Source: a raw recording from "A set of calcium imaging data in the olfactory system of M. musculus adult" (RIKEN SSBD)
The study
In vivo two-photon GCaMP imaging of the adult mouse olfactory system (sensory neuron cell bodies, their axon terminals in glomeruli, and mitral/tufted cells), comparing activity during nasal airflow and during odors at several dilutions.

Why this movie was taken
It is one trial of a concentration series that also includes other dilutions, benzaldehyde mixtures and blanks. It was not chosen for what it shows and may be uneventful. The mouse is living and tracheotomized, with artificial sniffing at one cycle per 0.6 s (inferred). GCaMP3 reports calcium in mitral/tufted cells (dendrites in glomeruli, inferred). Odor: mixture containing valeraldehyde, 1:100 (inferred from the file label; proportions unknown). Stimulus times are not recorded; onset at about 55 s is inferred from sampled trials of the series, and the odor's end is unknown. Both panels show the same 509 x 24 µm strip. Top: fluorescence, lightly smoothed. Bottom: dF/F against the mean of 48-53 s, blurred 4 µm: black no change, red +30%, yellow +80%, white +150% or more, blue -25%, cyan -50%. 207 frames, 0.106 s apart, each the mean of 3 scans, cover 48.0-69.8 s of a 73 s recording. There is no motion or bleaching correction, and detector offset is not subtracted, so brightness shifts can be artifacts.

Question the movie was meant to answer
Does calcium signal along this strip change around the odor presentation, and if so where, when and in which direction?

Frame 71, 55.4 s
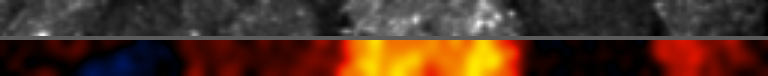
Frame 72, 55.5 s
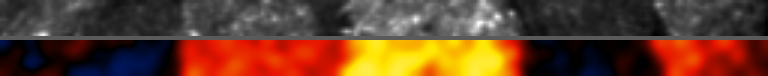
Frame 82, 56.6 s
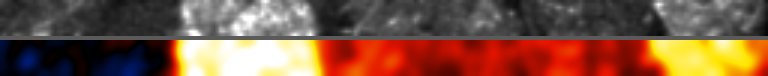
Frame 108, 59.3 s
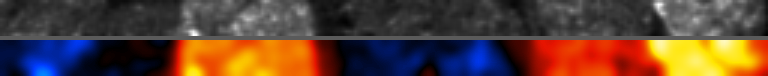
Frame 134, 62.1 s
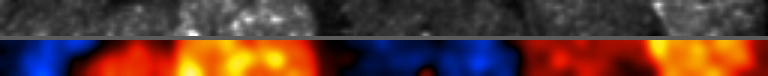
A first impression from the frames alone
The earliest responder is strongly excited for about one sniff, then falls silent while the odor probably continues. Seen: GCaMP3 rises from baseline at 55.2 s to about 100-108% at 55.8 s, reaches baseline by 57.0-57.3 s, then stays 6-12% low and without a sniff pulse until about 63 s, while neighboring tufts keep pulsing. From earlier comparison in the notes: at 1:8100 the same territory kept pulsing. Inference: a sensitive receptor's input is overdriven at 1:100 and shuts down, through sensory adaptation or depolarization block, presynaptic inhibition, or GABA on the tufts. Loss even of the airflow rhythm favors loss of input over a small subtractive inhibition. A simple focal shift would not abolish the pulse.

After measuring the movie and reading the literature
Strong odor briefly excites, then silences, one glomerulus
In the one strong-odor trial available, the olfactory unit that responds first was excited for about a second and then went quiet, losing even its small pulse with each sniff, until just after the odor probably ended, while in three weaker trials the same unit kept pulsing.

Each glomerulus of the mouse olfactory bulb gathers sensory axons that share a receptor. In this strip the tufts of its output cells pulse faintly with every artificial sniff, even in clean air. The central glomerulus, first to respond by one frame in 3 of 4 odor trials and tied in the other, does something striking at 1:100: it lights up, then goes quiet.

That is real in this trial. Calcium peaks at 103.5% at 55.8 s, crosses baseline at 57.3 s and stays near -8% until about 63 s. The sniff pulse, 4.1% before odor, falls to 0.07%, below the noise, and later returns to 4.9%. Four of four windows in the silence hold under a tenth of the baseline pulse. Two other glomeruli pulse at 15-20% meanwhile, and the image has not moved. "About one sniff" is nearer 1.4 cycles.

It is one trial. Full silence occurs in none of the four other movies, but none of those is a repeat at 1:100. Late in odor the glomerulus stands at +50, +29, +8 and -8% from weakest to strongest, with pulses in 3 of 3 weaker trials. Two of these four doses are the benzaldehyde mixture, so this is a suggestive order and not a dose-response curve.

The cause is untested. The first reader argued that losing the airflow rhythm favors loss of input. My check went partly against that: a neighboring territory that was never excited lost its pulse almost as completely, to 0.09 of baseline, for about two seconds in the same movie. Inhibition could do that too. What remains distinctive is a long silence after strong excitation, at the highest dose, in an early responder. Depolarization block of sensory neurons fits best, at about 50%; inhibition inside the bulb follows at about 33%. Recovery times do not follow dose, and dips after odor at 1:8100 and 1:2700 suggest that local inhibition contributes.

The phenomenon is in print. PMC11633753 shows the most sensitive glomerulus turning transient at high dose, dropping below baseline and rebounding, and finds the same in sensory axons with GABA-B and D2 receptors blocked. PMC11908152 attributes falling responses to bulb inhibition, though not to rapid adaptation. What is left as new is small: the sniff pulse measured to vanish for several seconds, once. The source paper could not be read, and the file label suggests that these data underlie one of its figures. Deciding between input loss and inhibition needs sensory-axon calcium in this glomerulus, repeats at each dilution of one mixture, and local GABA block.

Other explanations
1. Inhibition of the tufts within the bulb (periglomerular, short-axon or lateral), about 33%. For: near-complete transient pulse loss in an unexcited territory of the same movie (0.09 of baseline); post-odor dips; other glomeruli rise as this one falls; PMC11908152 models falling responses by bulb inhibition. Against: in the same movie the unexcited territory recovers its pulse by 57.3 s (1.05 of baseline) while this one stays at 0.02-0.08; PMC11908152 reports smaller responses, not rapid adaptation. Untested: local GABA block.
2. Presynaptic GABA-B/D2 inhibition of axon terminals, about 9%. Against: the like drop persisted with both blocked in PMC11633753. Not tested here.
3. Receptor desensitization without spike block, about 6%. Removes odor drive but does not by itself remove spontaneous and airflow drive.
4. Block of the mitral/tufted cells themselves, about 2%. Sustained depolarization should not leave calcium below baseline (inference).
5. Motion, focus, bleaching or failed sniffing, under 1%.

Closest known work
Nearest: PMC11633753 (opened), Sci Adv 2024. Same: mouse mitral/tufted glomeruli; the most sensitive, first-activated one turns from sustained to transient at high dose, falls below baseline (adaptation index about 1.15), peaks lower and rebounds; assigned to depolarization block in sensory neurons. Different: ethyl tiglate and hexyl acetate, GCaMP6f; freely breathing is my inference from its irregular-breathing exclusions. A keyword search of it returned no passage on glomerular respiratory pulses. Rebound delay rises with dose there; here mixed.
PMC11908152 (opened), preprint 2025. Same: tuft responses rise then fall with dose, most in sensitive glomeruli. Different: awake; smaller responses rather than rapid adaptation; attributed to bulb inhibition.
PMC12236928 (opened), preprint 2025. Early glomeruli suppress output cells of later ones; here the first responder falls silent.
Lecoq et al. 2009, peripheral adaptation, not opened (seen in a reference list).
Left as new: only the measured loss of the sniff pulse under artificial sniffing, in one trial.

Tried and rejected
Motion, focus, saturation, repeated frames and failed sniffing: rejected. Display or averaging: three scans per 0.106 s frame give 5.7 samples per 0.6 s cycle, and the same processing shows pulses before, after and beside the silence, so averaging did not erase them; gray and color panels agree. Excerpting: 48-69.8 s includes onset and recovery, but not later rebound. Permanent damage: unlikely, pulses return and file 22 responds fully (trial order inferred from file numbers).
Withdrawn from my first report: that suppressed territories always keep 25-50% of their pulse, so pulse loss favors lost input. Sliding windows refute this (as low as 0.09). Also withdrawn: that recovery at 1:100 is no later than at 1:8100; it depends on the criterion (63.66 v 63.02 s for a 10% rise).
Also seen: pulses drop without silence in excited or recovering territories (x 665-745 at 1:2700, 0.17 of baseline at +51%; x 190-305 at 1:2700 after odor, 0.14 at +7%), so a weak pulse alone does not identify a mechanism.

